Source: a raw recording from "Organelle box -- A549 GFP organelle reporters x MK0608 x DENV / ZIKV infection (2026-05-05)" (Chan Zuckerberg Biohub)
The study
Live A549 human lung adenocarcinoma cells carrying a GFP organelle marker and an mCherry virus reporter were imaged with dengue virus (DENV), Zika virus or no infection, and with MK-0608, an inhibitor of viral genome replication, or its solvent DMSO. The collection pairs organelle, virus-reporter and label-free images across these conditions.

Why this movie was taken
It is one of 16 fields of the uninfected, 30 µM MK-0608 control; uninfected DMSO fields (well B2) are the vehicle comparison. Top left: GFP-SEC61B (endoplasmic reticulum), maximum projection that may not span the whole cell depth. Top right: label-free phase, one plane. Bottom left: mCherry pAL40, a DENV infection sensor; from general knowledge, such sensors are anchored in the endoplasmic reticulum and move to the nucleus when cut by viral protease. Bottom right: merge, GFP green, mCherry magenta. Spinning-disk confocal, 0.353 µm per pixel, gamma 0.7; bright parts can saturate. Four frames at 0, 6, 12 and 18 h after the first; one has no cells in focus and is black. Time of drug addition is not given. Cells may move, divide or detach unseen between frames.

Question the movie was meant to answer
Without virus and with the drug, how do the reticulum marker, the sensor's location and the cells compare from frame to frame over 18 h?

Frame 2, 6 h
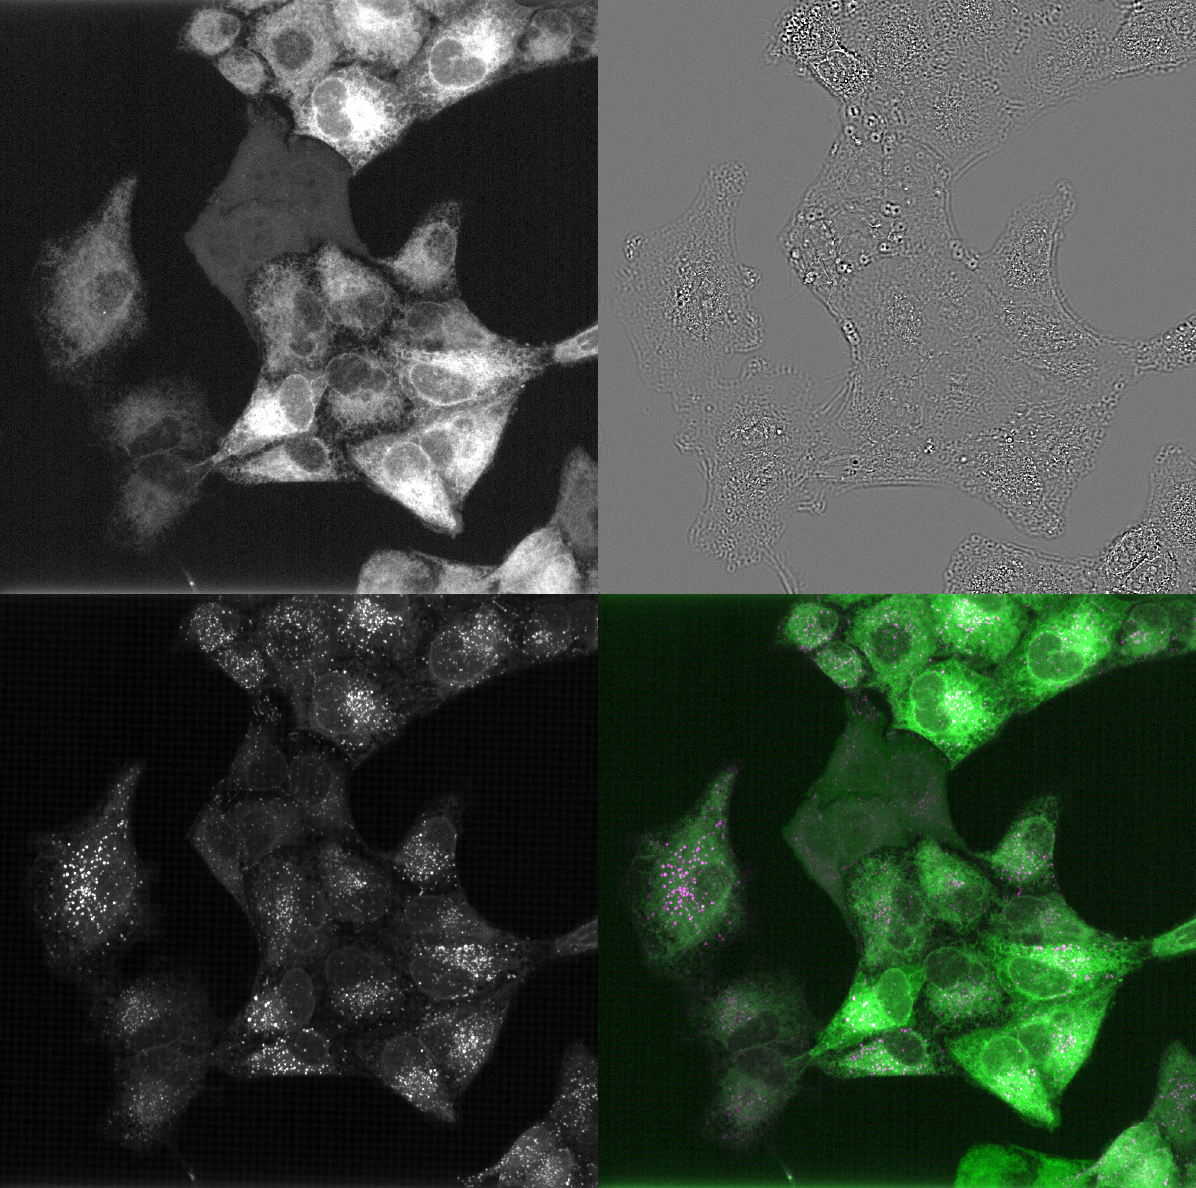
These A549 lung epithelial cells carry reporters for the compartment dengue exploits. SEC61B, a subunit of the ER protein-translocation channel, marks the membrane network continuous with the nuclear envelope. In infected cells, dengue remodels this membrane for genome replication, and its protease would cut the ER-anchored sensor and send mCherry into the nucleus. MK-0608 is a nucleoside analogue that blocks viral RNA synthesis. With no virus here, the experiment asks whether the drug, time or imaging alone alters the ER, sensor or cells; the vehicle wells are needed to isolate the drug's effect.

At 6 h, the earliest view here, most cells keep an ordered ER: GFP-SEC61B outlines nuclei, is dense beside them and thins into peripheral lace. Expression varies widely between cells. The sensor faintly rims nuclei without filling them, so there is no sign of cleavage. Its bright juxtanuclear puncta cannot mean infection; they are probably mCherry accumulating in lysosomes, or aggregates.

One patch of neighbouring cells has dim, even GFP without a network, yet keeps faint sensor rims. It may be a clone with untethered GFP; loss of the ER itself seems less likely. The cells are mostly spread and attached in colonies, with no widespread rounding.

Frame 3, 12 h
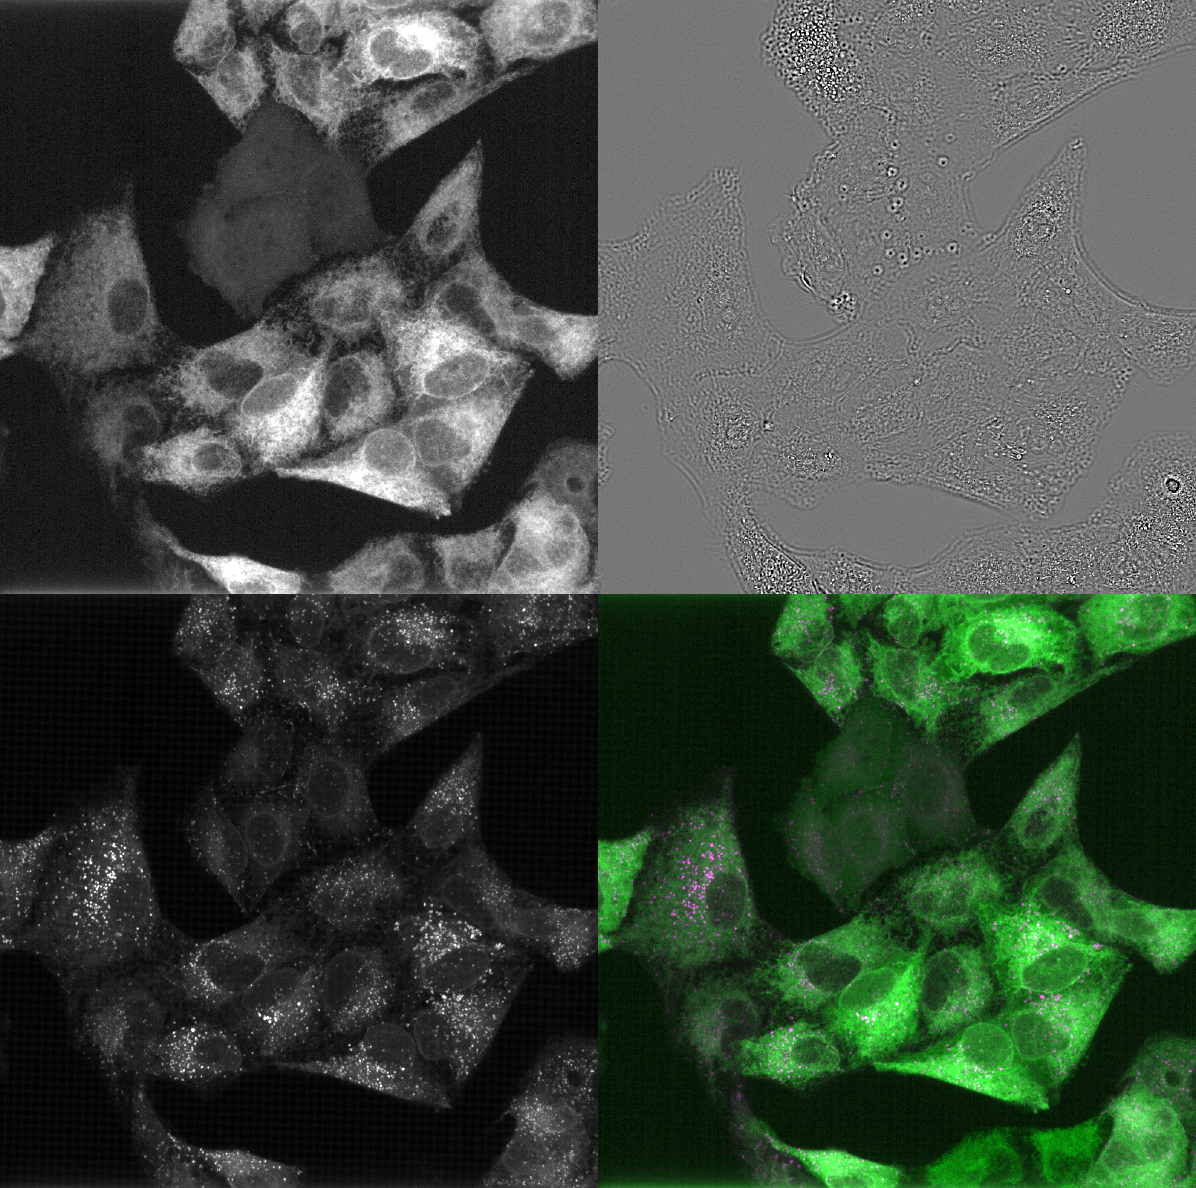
The uninfected cells stay motile and well attached under MK-0608, rearranging their colony while keeping the ER intact. At 6 h the outlying cells were linked to the central group only by thin processes and margins; now they meet it along broad, spread edges, others have entered from outside the field, and cells cover about 60% of it, up from about half. Crawling and spreading probably explain this; any divisions between frames would be missed. GFP-SEC61B still outlines nuclei, crowds beside them and thins into lace, clearest where cell edges have flattened. ER tubules, which in other cells follow microtubules and ER contacts, have evidently been redistributed as cells changed shape.

The sensor still rims nuclei without filling them, so six more hours bring no sign of cleavage or sensor release. Its puncta remain mostly juxtanuclear but are slightly dimmer, while the diffuse sensor is steady; whatever they are, they are not building up.

The dim patch persists, with about four sensor-rimmed nuclei at both times and even, networkless GFP. It has spread over roughly a third more area as its GFP weakened a little. Cells that keep spreading favour an inherited expression difference over acute ER injury, though neither frame proves it.

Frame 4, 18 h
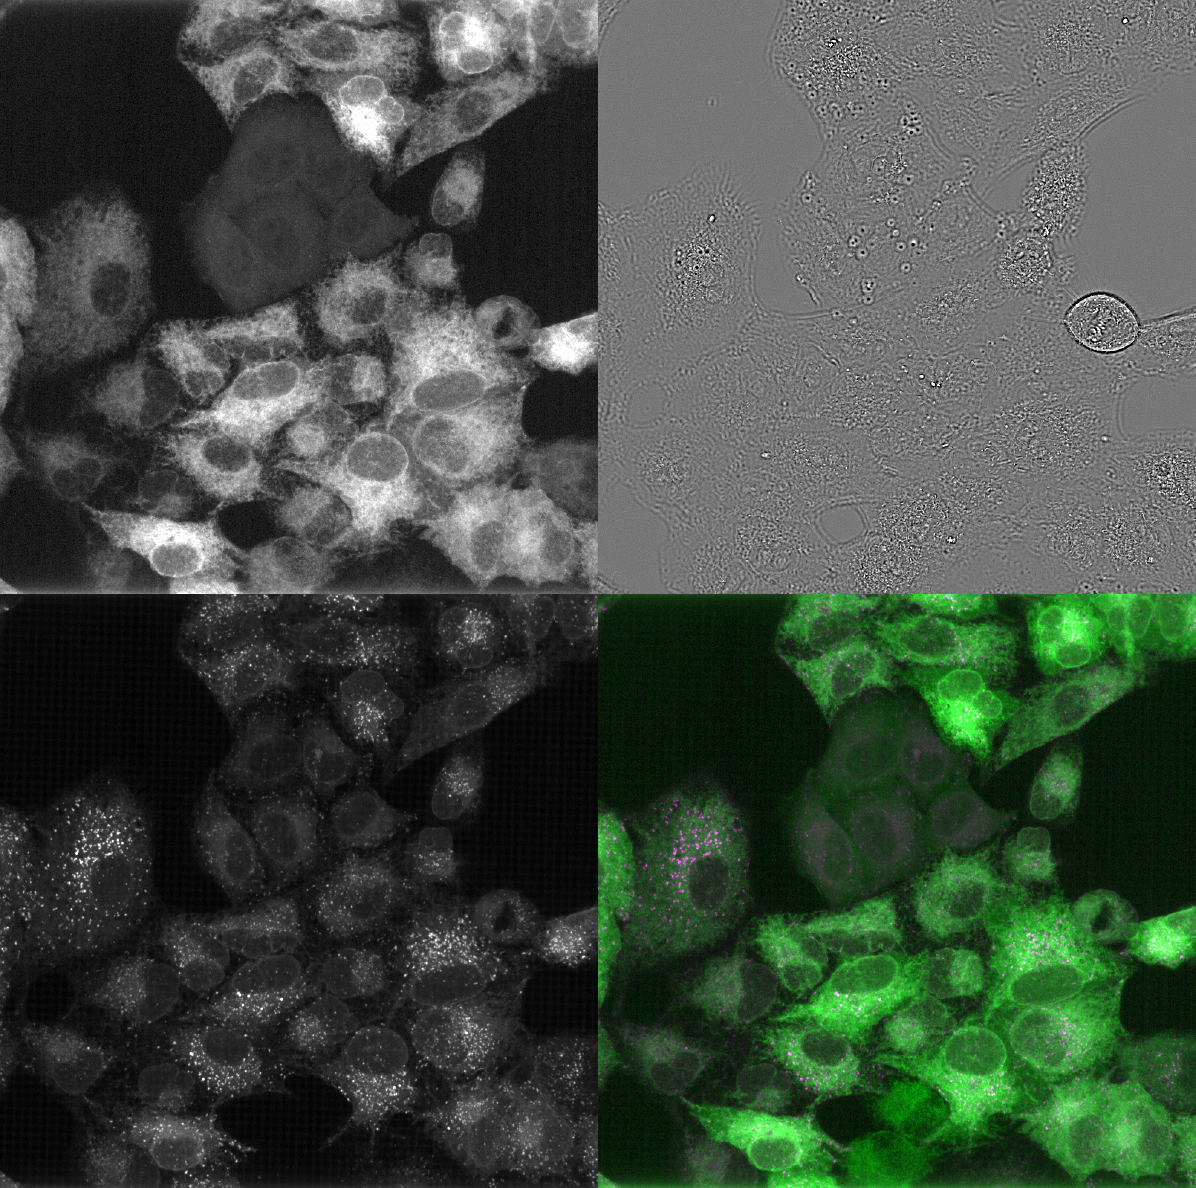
The uninfected cells are still dividing under MK-0608 as their colonies merge. One cell at the colony edge has rounded to about 26 by 21 µm, with retraction fibres and with both SEC61B and the sensor surrounding a dark, irregular centre; it is probably in mitosis, when ER packs outside a membrane-free spindle zone [PMC9066052]. At least three places that held one cell at 12 h, including the spindle-shaped cell beside the dim patch, now hold two small cells with ER massed at one side of the nucleus, probably daughters not yet fully spread; each member of a pair carries sensor puncta. Division, spreading and migration together have nearly closed the gap to the lower group, and cells cover about 70% of the field.

The dim patch now shows about five sensor-rimmed nuclei instead of four, through division or arrival of a similar cell, which further argues against acute ER injury. Its GFP is again slightly weaker as it spreads.

Elsewhere the ER stays reticular and the sensor still rims nuclei. Its puncta stay juxtanuclear but carry less of the signal, about 11% against 14% at 12 h, so they are not accumulating; dilution among daughters, turnover or bleaching could each contribute. Neither time nor drug visibly mimics infection here. Whether MK-0608 slows division needs the vehicle wells.

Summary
A549 cells make membrane proteins in an ER continuous with the nuclear envelope. SEC61B marks this network, and the DENV sensor should stay anchored in it unless viral protease cuts it free. The cells are uninfected and treated with MK-0608, which blocks viral RNA synthesis, so the movie tests what happens without the virus.

At 6 h most cells had dense ER beside the nucleus, a bright nuclear rim and peripheral lace. The sensor rimmed nuclei and collected in juxtanuclear puncta, probably lysosomes, where mCherry resists acid [PMC3931630], or aggregates. By 12 h cells had spread, moved and broadened their contacts, redistributing their ER without losing its network. By 18 h the colonies had largely merged, cell cover having risen from about 50% to 70%. One edge cell was rounded, with ER around a dark centre, probably in mitosis, and at least three neighbouring pairs were probably recent daughters. The puncta slowly dimmed while the diffuse sensor held steady. The dim, networkless patch persisted and spread. Migration, spreading and probable division explain the changes better than ER damage does.

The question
From 6 to 18 h, SEC61B stays reticular and perinuclear in most cells at nearly constant typical brightness, changing mainly with cell shape. The sensor stays at nuclear rims and in cytoplasmic puncta, and I see no nucleus filled with mCherry. A similar ER-anchored reporter in U2OS cells likewise stayed out of nuclei without virus, but began moving in about 8 h after infection [PMC9640912]. The puncta's share of sensor signal falls from about 17% to 11%. Three vehicle fields and two other drug fields also show falling shares, so the loss is not specific to MK-0608; dilution, turnover or bleaching could cause it. The same vehicle fields also keep reticular ER and rimmed nuclei, grow crowded and contain rounded, probably mitotic cells. No gross drug effect is therefore visible, but division rates were not counted and one well per condition cannot exclude a subtle one. Losses between frames would be missed, and the 0 h frame has no cells in focus, so the first six hours here are unknown. Sensor responsiveness needs infected wells.

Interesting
First, the dim patch has sensor rims but fewer, fainter puncta, and phase shows ring-like vesicles over it at all three times. Its GFP weakens by roughly a quarter above background as it spreads. The even signal, as strong over nuclei as cytoplasm at 6 h, could be untethered GFP or autofluorescence in SEC61B-negative cells. A vehicle field also has evenly dim cells, with plentiful puncta, so the drug need not cause dim GFP and strong SEC61B is not required for puncta. Confidence is moderate for a stable expression difference, low for its nature. Sort the patch, blot GFP, and stain ER and lysosomes.

Second, a few cells in the lower group show SEC61B but almost no sensor. They probably silenced or lost it, and would be blind to infection. Their mCherry signal is barely above empty background despite strong GFP, so puncta are unlikely to be GFP bleed-through and probably come from the sensor, with moderate confidence. Sort them, and test mCherry expression and LAMP1 overlap.

Third, some nuclei in the upper group look lobed or multiple at all three times. Vehicle cells show lobed and multiple nuclei too, including one large cell with about three, so this is more likely A549 ploidy, faulty division or overlap in projection than a drug effect. Use DNA staining, z-stacks and counts in both wells.

